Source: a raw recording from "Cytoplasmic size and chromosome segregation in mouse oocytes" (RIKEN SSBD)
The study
The authors artificially decrease or enlarge the cytoplasm of mouse oocytes and film them, with controls, through meiosis I, to test whether cytoplasmic size affects the acentrosomal spindle and chromosome segregation.

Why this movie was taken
It is one of many recordings made to compare oocytes with halved, doubled or control cytoplasm. Which of these this oocyte is was not recorded, nor was the stage at the first frame. Left panel: confocal fluorescence, a maximum projection of 11 planes 4 µm apart, so depth is lost. The archive names no markers; green (EGFP channel) is probably spindle microtubules and magenta (mCherry channel) probably chromosomes, both inferred. Right panel: transmitted light, middle plane only. The field is 53 µm (0.119 µm per pixel), so not all of the oocyte need be in view. 200 frames, about 5.03 min apart, from 0 to 1000 min; 26 are missing and black. Jumps of the whole field are probably the microscope re-centring on the chromosomes. Images are smoothed, with gamma 0.8 and one fixed contrast per channel, so a weak channel can show mostly background; bleaching is uncorrected.

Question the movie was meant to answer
How do the spindle and chromosomes behave over time in an oocyte of a given cytoplasmic size?

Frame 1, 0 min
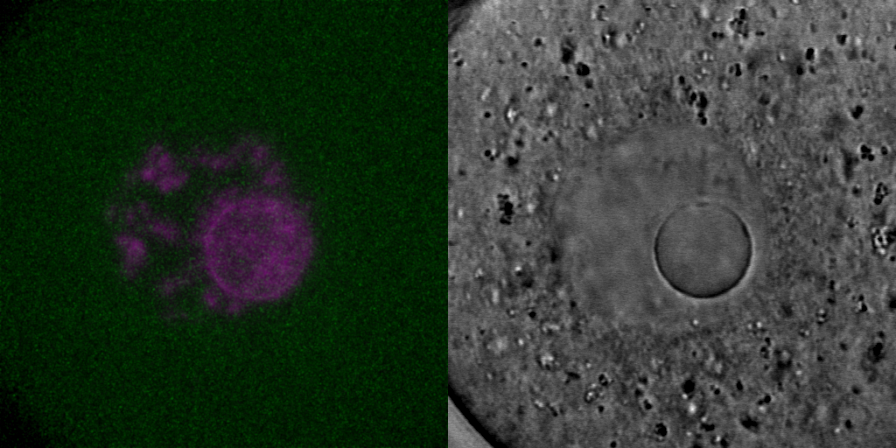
This is a fully grown mouse oocyte still in prophase I, with its nucleus, the germinal vesicle, intact. The nucleus is a smooth zone about 25 µm wide that excludes the granular cytoplasm, and it holds one large, round nucleolus. The probable chromosome marker rings this nucleolus and forms clumps elsewhere in the nucleus, many apparently near its edge. A chromatin ring of this kind is typical of oocytes competent to resume meiosis, though the projection flattens its true arrangement. The probable microtubule marker is only diffuse, as expected before a spindle exists, although a weak signal could hide a fine cytoplasmic network.

In other mouse oocytes, falling cAMP lets CDK1 activate and the nuclear envelope break down. Microtubules then grow around the chromosomes from many acentriolar organising centres, which sort into a bipolar spindle without centrosomes. The spindle moves to the cortex, and anaphase I sends half of the homologous chromosomes into a small polar body.

The experiment asks whether cytoplasmic volume alters this. A larger cytoplasm could supply more spindle material, but could also dilute nuclear factors that help organise the poles or restrain anaphase. The oocyte extends beyond the field, so its size class cannot be judged here.

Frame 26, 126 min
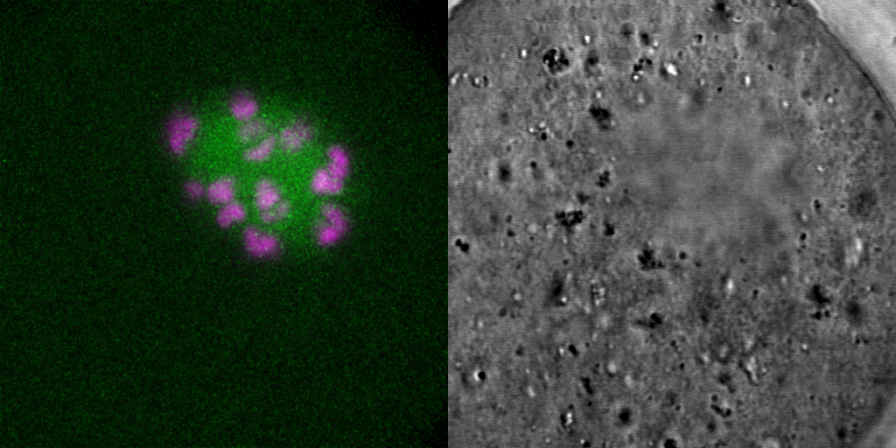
The oocyte has resumed meiosis and is building a spindle around its chromosomes. The nucleolus is smaller but still visible at 15 min; by 20 min it and the smooth nuclear boundary are gone, so the envelope broke down between these times and CDK1 was probably already rising at 0 min. Chromatin compacts into brighter threads and a dense cluster, then gathers tightly by 30-35 min, as the microtubule signal first appears among it.

Microtubules then build up quickly. By 60 min they form a mass, with separate bivalents over much of its surface. Their confinement near chromatin fits Ran-GTP-driven assembly and supports the marker's identity. Outward pushing by microtubules probably spreads the bivalents, as in other mouse oocytes.

The mass lengthens by 75 min and stays elongated, about 21 by 13 µm at 85-111 min and still about 20 by 14 µm at 126 min. This could be an early, imperfect spindle axis, but two poles are not clear. Bivalents remain scattered: this is early prometaphase. After about 100 min the assembly also leaves the oocyte's centre, going from about 30 µm to about 20-22 µm from the nearest visible cortex by 126 min. This could be early migration, or the oocyte rolling so that an existing offset comes into view.

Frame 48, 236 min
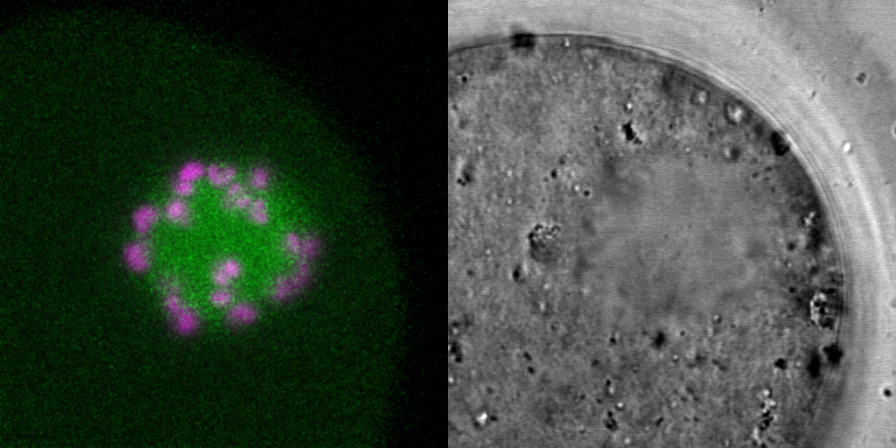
The oocyte spends these 110 minutes in prometaphase, with its bivalents held on the outside of a microtubule ball in which two poles cannot be made out. The elongated mass rounds up early, so that by about 146-206 min it is nearly circular in projection, and its microtubule area grows by roughly a quarter to a third, from about 20 by 14 to 20 by 18 µm. Assembly therefore continues, more slowly, alongside internal rearrangement; rotation of a longer spindle toward the viewer could account for some of the rounding. Bivalents keep changing neighbours, and by 236 min most lie around the rim, leaving a microtubule-rich centre with only a few overlying it.

This fits outward transport along microtubules, probably by plus-end-directed motors on chromosome arms. In other mouse oocytes it produces a "prometaphase belt" around the forming spindle. Here the ring could be such a belt seen nearly end-on, or a shell flattened by projection; an end-on view could also hide a spindle axis.

A slow bipolar transition is normal without centrosomes: in other mouse oocytes meiosis I spindle formation takes 4-6 h [PMC7253481], so it does not reveal cytoplasmic size. The spindle lies off-centre and scarcely moves, its centre staying about 18-20 µm from the cortex, and the bivalents show no metaphase alignment or separation.

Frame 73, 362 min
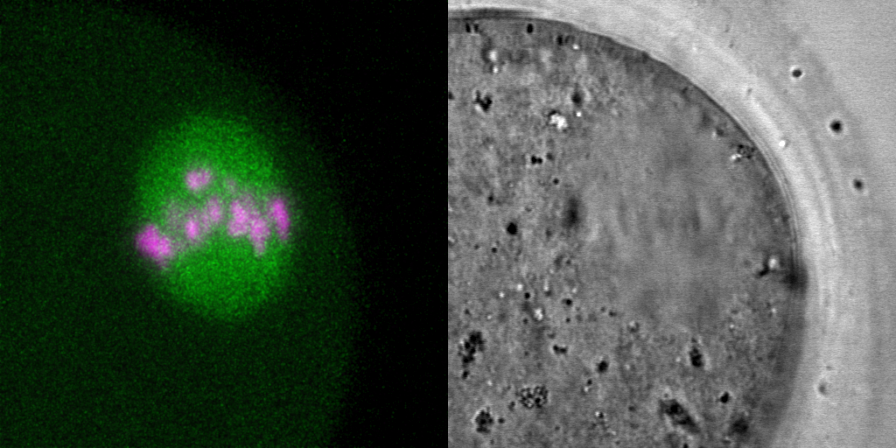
The oocyte now has a clearly bipolar spindle, and its bivalents are gathering at the equator in late prometaphase. Through 302 min the bivalents hold a steady ring. From about 307 to 332 min the spindle's long axis emerges, from about 20-21 to 25 µm, while its width stays near 17-18 µm and microtubules come to extend beyond one side of a tilted ring. That much is probably a prometaphase belt turning from end-on to side view, perhaps with some elongation, so the spindle may have been bipolar before its poles could be seen.

After 332 min the spindle's outline hardly changes, yet the spread of bivalents along its axis falls by about half by 362 min. This is genuine congression rather than rotation. Alignment is incomplete: at 332-352 min a cluster lies well off the equator, near one pole, and at 362 min at least one bivalent still sits poleward. Kinetochores are probably still correcting their attachments, with no anaphase yet. The broad, rounded poles fit assembly without centrosomes.

The spindle centre comes about 4 µm nearer the cortex, to about 14 µm, possibly the start of migration, though rotation could contribute. Its axis lies roughly parallel to the nearest cortex in projection.

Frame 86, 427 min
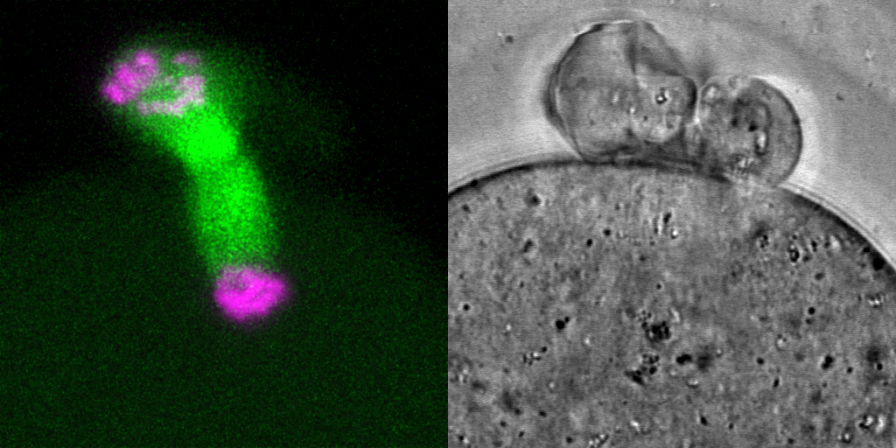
The oocyte completes anaphase I and is now extruding its first polar body. By 372 min the stray bivalents have joined a tight plate, stretched along the spindle axis, as expected when homologues are pulled toward opposite poles. The plate then reopens into an oblique ring through 407 min, more likely spindle tilt than lost alignment. Meanwhile the spindle moves to about 11 µm from the cortex and lies roughly parallel to it in projection.

The chromosome array stretches between 407 and 412 min, and two sets lie 21 µm apart by 417 min and 27 µm by 422 min. This abruptness fits APC/C activation and separase cleaving arm cohesin. No laggards are visible between the sets, but equal numbers cannot be confirmed.

Within 10-15 min the spindle also swings from parallel to nearly perpendicular to the cortex. At 417 min the cortex bulges on both sides of a notch: one bulge holds the outer set, while the other, beside the spindle's inner half, holds no chromosomes. In activated mouse eggs a parallel anaphase II spindle likewise raises a protrusion over each set before it rotates [PMC8448345]. The empty lobe is therefore probably cortex raised by the inner set before it swung inward, though an unrelated bleb is possible. By 427 min midzone microtubules are brightest near the neck, probably compacted by the furrow.

Anaphase about 6.5 h after envelope breakdown does not by itself reveal cytoplasmic size.

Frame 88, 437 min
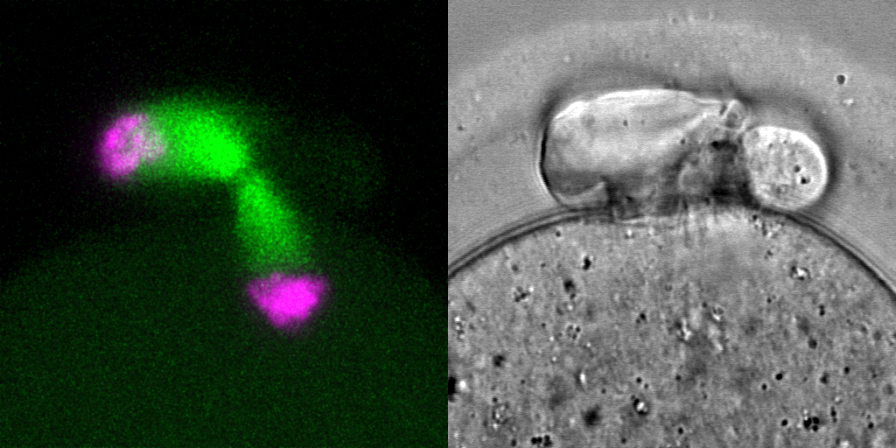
The oocyte is in late cytokinesis of meiosis I: its contractile furrow, presumably driven by actin and myosin, is squeezing the central spindle. The microtubule bundle narrows at the neck from about 7 to 2-3 µm, mostly by 432 min. Marker signal still bridges the neck, so abscission is not shown. Microtubules remain densest beside it, especially on the polar body side, consistent with bundling of overlapping midzone fibres into a midbody.

The spindle also bends by roughly 60° at this narrow point, as its outer half swings to lie along the oocyte surface. The polar body elongates the same way, so confinement beneath the zona, or uneven furrowing, probably turns it. Chromosome separation hardly changes in a straight line, at about 26-27 µm, but is nearer 30 µm along the bend, allowing slight further elongation.

The outer chromosomes close from an open ring into a compact cluster, though rotation could contribute. No laggards are visible. The smaller lobe rounds up without detectable chromosomes and persists. A protrusion that loses its chromosome set usually collapses in activated eggs [PMC8448345], so this one may have been pinched off, or partly so, by the furrow; a bleb would look similar.

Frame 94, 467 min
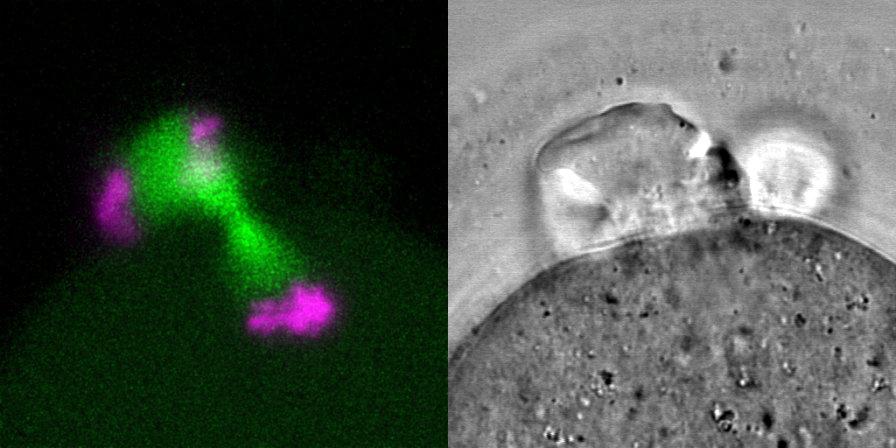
The two daughters of meiosis I now treat their chromosomes differently: the polar body's set splits into two groups while the oocyte's stays together. The outer cluster opens by 442-447 min, and by 467 min its groups lie about 12 µm apart with microtubules between them. The group near the neck is therefore probably not a laggard from anaphase but part of the outer set that moved back. Pushing by remaining microtubules, or a disorganised new spindle, could spread them; polar body rotation could exaggerate the gap. Sister separation is not shown. The closure I described at 437 min was therefore temporary or a tilted view.

The oocyte's set stays condensed and flattens across its spindle end, consistent with bypassing interphase toward meiosis II.

Midzone signal fades on the polar body side, probably through disassembly, though bleaching may contribute. The polar body rounds and the spindle bend relaxes to about 20°, yet a bridge 2-3 µm wide persists, so abscission is still not shown.

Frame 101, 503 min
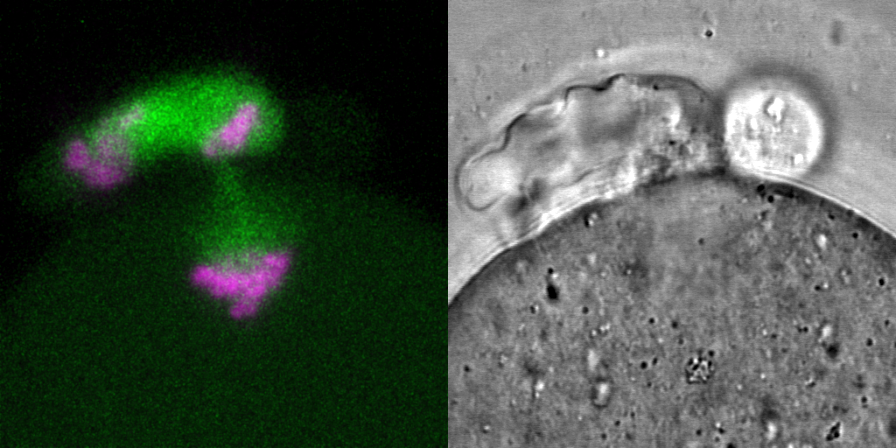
The oocyte is dismantling the central spindle from anaphase I while the polar body keeps a dense microtubule array. Microtubules on the oocyte side fade from a bright bundle to a faint cone, mostly after 477 min. Because the polar body's signal stays strong, this is probably local disassembly, with bleaching only a minor factor. By 503 min the bridge is barely detectable at the neck, consistent with approaching abscission without proving it.

The polar body lengthens along the oocyte surface from about 24 to 32 µm, and its outer membrane becomes scalloped. Its two chromosome groups move from about 12 to 17 µm apart. Microtubules could push them apart, or the flattening polar body could carry them passively. By 503 min microtubules also extend beyond the neck-side group, so that group does not simply cap the array.

The oocyte's chromosomes remain condensed but loosen from a flat plate into a broad wedge, perhaps reorganising for meiosis II. No bipolar metaphase II spindle is visible. The rounded bleb still shows no chromosomes.

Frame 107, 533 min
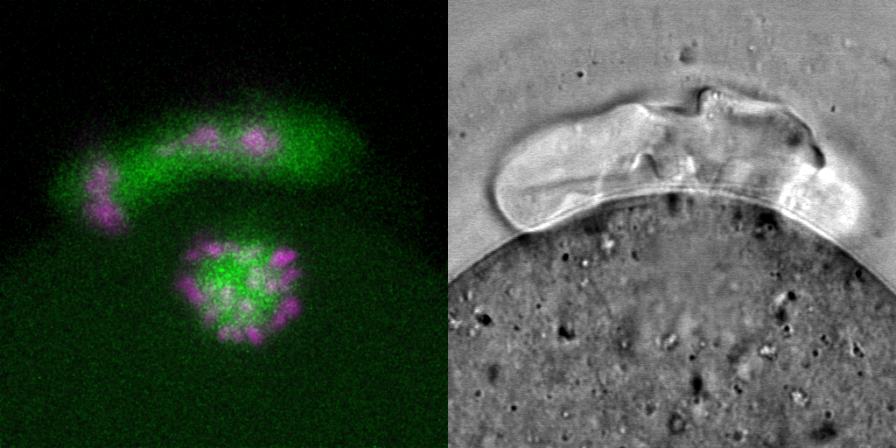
The oocyte has moved directly into prometaphase II, building a new spindle among chromosomes that stay condensed. The wedge opens into a cup by 513 min as microtubules appear within it. By 523-533 min single chromosomes surround a brightening microtubule ball, with a few over its centre, supporting my suggestion of reorganisation for meiosis II. High CDK1 activity and chromatin-driven assembly probably drive this. The outward arrangement resembles meiosis I, but the assembly is only about 14 µm across, perhaps because half the chromosomes are gone. No clear poles or metaphase alignment are visible; the ring may be a projected shell.

The bridge is only a trace by 513 min and is lost into background by about 523 min, and the leftover cone fades by 533 min, so the old central spindle is almost gone; membrane abscission remains unproven.

In the polar body, the dense microtubule array dims by 513 min and becomes more diffuse, suggesting disassembly. Its chromosomes scatter further, with an extra group between the earlier two, while its cytoplasm spreads along the oocyte to about 38 µm.

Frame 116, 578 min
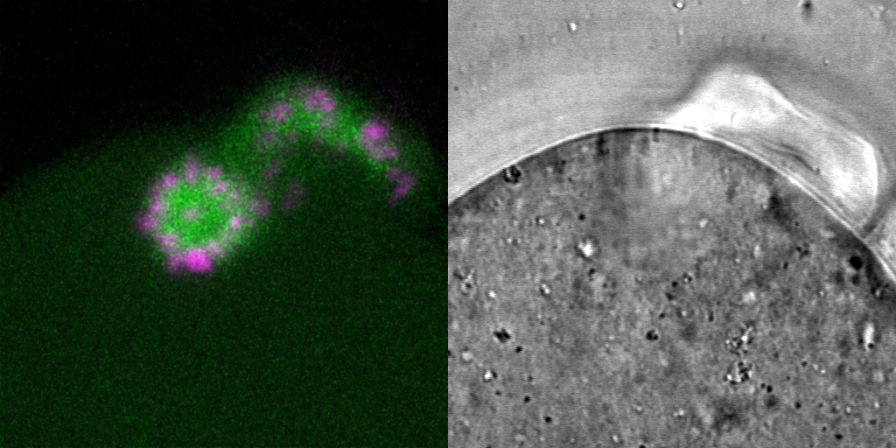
The oocyte is probably organising its meiosis II chromosomes into a prometaphase belt. The chromosomes over the microtubule centre largely clear to the rim by 553 min, leaving a ring about 13-14 µm across with usually only one or a few still inside. A full shell would project chromosomes over the centre, so a ring seen nearly end-on now looks likelier than the shell I allowed at 533 min. As in meiosis I, that view could hide a bipolar axis. The assembly does not grow, and anaphase II is not visible, as expected without fertilisation.

The polar body shifts sideways along the oocyte surface, from over the new spindle to beside it, mostly after 553 min. This relative movement fits loss of the midzone tether but does not prove abscission; oocyte rolling could contribute. The polar body's chromosomes scatter into more groups among diffuse microtubule signal, without forming a clear spindle. Faint chromosomes beside the oocyte's ring probably belong to the polar body, overlapping in projection.

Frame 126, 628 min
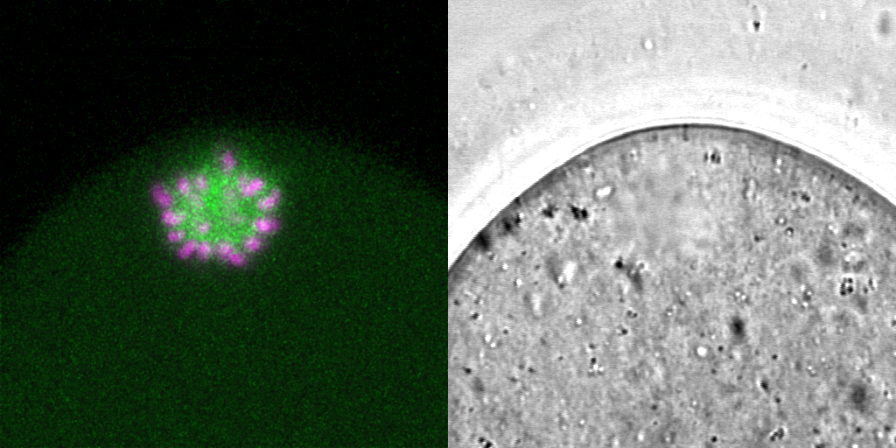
The oocyte remains in prometaphase II, and its chromosome belt is still unstable. The ring holds at 588 min, but by 593 min microtubules extend past the chromosomes toward the cortex, and through 618 min several chromosomes lie over the centre. By 628 min most are back at the rim. A rocking spindle seen first near end-on, then tilted, could explain this, as could chromosomes moving inward while kinetochores correct their attachments; projection cannot separate these. My end-on belt at 578 min is therefore plausible but not settled.

The assembly widens modestly, from about 13 to 15 µm. Individual rod-like chromosomes are now easier to resolve, roughly 17-18 of the 20 dyads expected, with some probably overlapping. None show separating sisters.

The polar body keeps sliding along the oocyte surface, from about 20 µm from the new spindle at 578 min to at least 26 µm at 588 min; it is then lost because the view re-centres on the spindle. The faint chromosomes beside the ring travel with it, confirming they were not the oocyte's. So much separation without a visible bridge makes completed abscission likelier, though still unproven.

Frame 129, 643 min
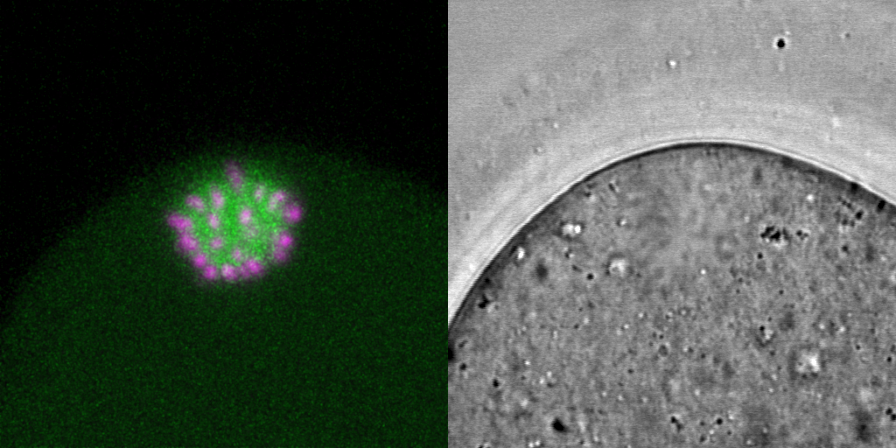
The oocyte remains in prometaphase II, and its chromosomes are still rearranging over the spindle surface. At 628 min only about two lay over the microtubule centre; by 633 min several do, and by 643 min about five or six, while the rest stay at the rim. They could be moving inward toward a plate, since a plate seen end-on would look like a filling disc, but the view does not establish this. The persistence of inner chromosomes weakens the hollow, strictly end-on belt I proposed at 578 min; a tilted belt, a filling plate, or a partial shell with chromosomes on the near or far face would fit better. Kinetochores exchanging microtubule attachments could produce such movements, but slow spindle rotation would look similar.

The assembly stays about 15 µm wide and just beneath the cortex, so microtubule growth and loss seem roughly balanced. About 19 chromosomes can now be separated, close to the 20 dyads expected, which argues against a gross segregation error in meiosis I, although overlap prevents an exact count. No sister separation is visible.

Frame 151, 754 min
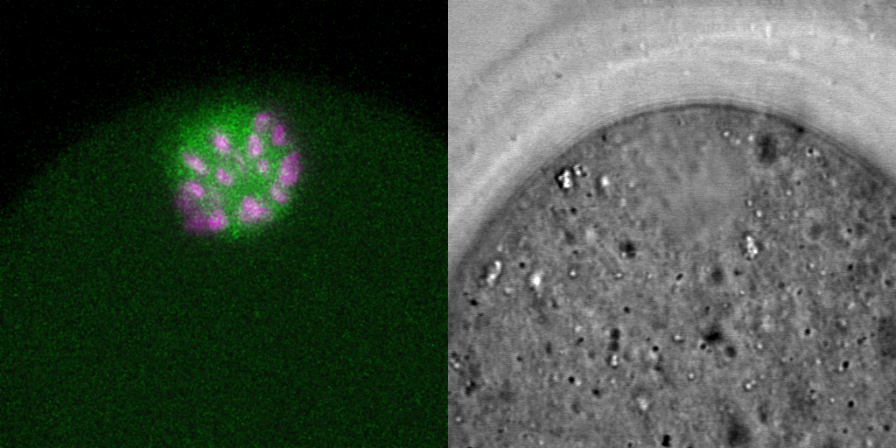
The oocyte is probably filling in its chromosome belt to form a metaphase II plate, seen nearly end-on, although an incompletely aligned prometaphase II spindle remains possible. At 663 and 719 min chromosomes spread fairly evenly across the whole microtubule face rather than forming a hollow ring, as expected if they move inward through the spindle: a plate seen end-on looks like a filled disc.

The spindle also seems to rock. At 678, 734 and 754 min microtubules project a few micrometres beyond most chromosomes on the cortical side, probably a pole tilting into view, whereas at 719 min the face is again evenly covered. An axis mostly along the line of sight would run roughly parallel to the nearby cortex, typical of mouse meiosis II spindles, but projection cannot prove it.

Chromosomes still spread over about 15 µm beneath the cortex. No sister separation is visible, consistent with arrest pending fertilisation, probably through Emi2 restraining APC/C.

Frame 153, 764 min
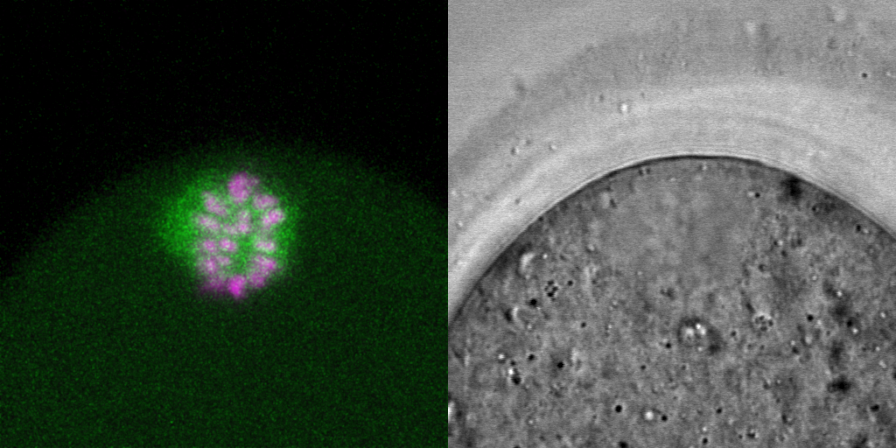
The oocyte's meiosis II spindle is probably turning, so its chromosome plate now appears oblique rather than nearly face-on. The chromosome group remains about 15 µm long at right angles to the cortex, but narrows along the cortex from about 14-15 to 10-11 µm, mostly between 759 and 764 min. Microtubules now project about 4-5 µm beyond one side and only 1-2 µm beyond the other. A flat plate tilted by roughly 45° would give these proportions, whereas simple compaction should shorten both dimensions. Some chromosomes could also be moving toward the equator.

The longer projection runs beside the cortex, supporting my earlier suggestion of a spindle axis roughly parallel to it. Its one-sidedness could reflect incomplete alignment, unequal half-spindles, or a weaker signal from the deeper pole.

Chromosomes remain individually visible, with no sister separation, so the stage is still late prometaphase II or metaphase II, not anaphase. What turns the spindle is unresolved: it could rotate within the cytoplasm or with the whole oocyte.

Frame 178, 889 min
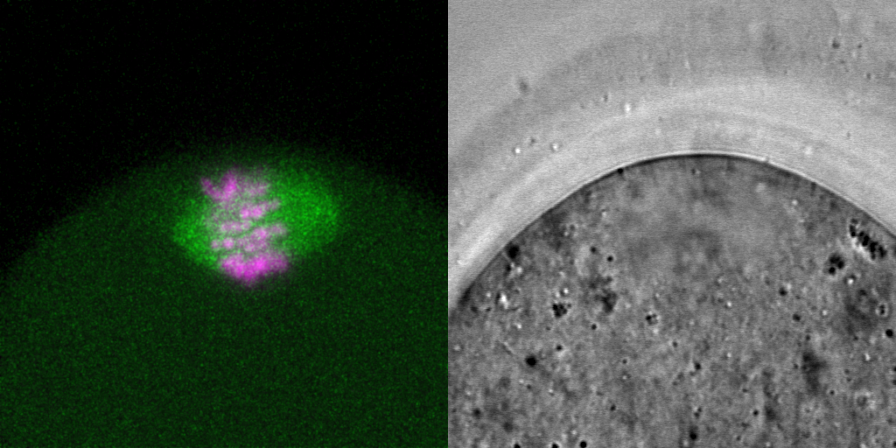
The oocyte now clearly has a bipolar meiosis II spindle, seen nearly side-on, about 20 µm long and roughly parallel to the nearby cortex. Its axis is mostly oblique or nearly end-on through 869 min, but swings repeatedly: at 854 min chromosomes briefly form an oblique band with microtubules beyond both faces, and by 859 min they are a disc again, still about 15-17 µm across at 869 min. By 884-889 min they form a band about 14 µm across and 8-10 µm thick, with microtubules reaching 4-6 µm beyond each side. Such changes within 5-20 min fit rotation better than fresh congression, and support the end-on view inferred at 754 min. Whole-oocyte rolling could cause the turns.

Many chromosomes lie as rods along the spindle axis, as expected if sister kinetochores are pulled toward opposite poles. The band is broad, so residual tilt or incomplete alignment remains possible, and my flat-plate estimate of 45° at 764 min was too simple. No gap opens between chromosome sets, so late prometaphase II or metaphase II persists, consistent with arrest pending fertilisation.

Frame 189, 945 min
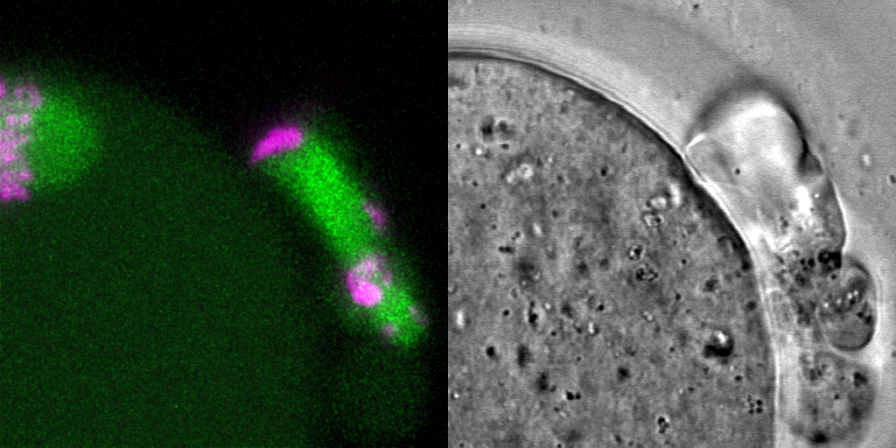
The oocyte remains arrested-looking in meiosis II, while its detached-looking first polar body appears to be breaking down. The spindle tips back within about 10 min: the band seen at 889 min reopens by 899 min into a disc about 13-15 µm across and stays oblique through 935 min. This quick reversal supports a rocking spindle rather than renewed misalignment. No sister separation is visible, although half the spindle is outside the field by 945 min.

The polar body re-enters view mainly because the field shifts, since its distance from the spindle stays near 28-31 µm. It is now divided into several lobes, one clear and swollen, suggesting fragmentation. Its chromatin forms a compact cap, a dense lump about 20 µm away and smaller groups, without a recognisable metaphase plate. The probable microtubule marker is strong between them, but without visible fibres; regrown microtubules or marker concentrated in shrunken cytoplasm could explain this. The oocyte cortex runs smoothly past with no visible bridge, making completed abscission likelier still.

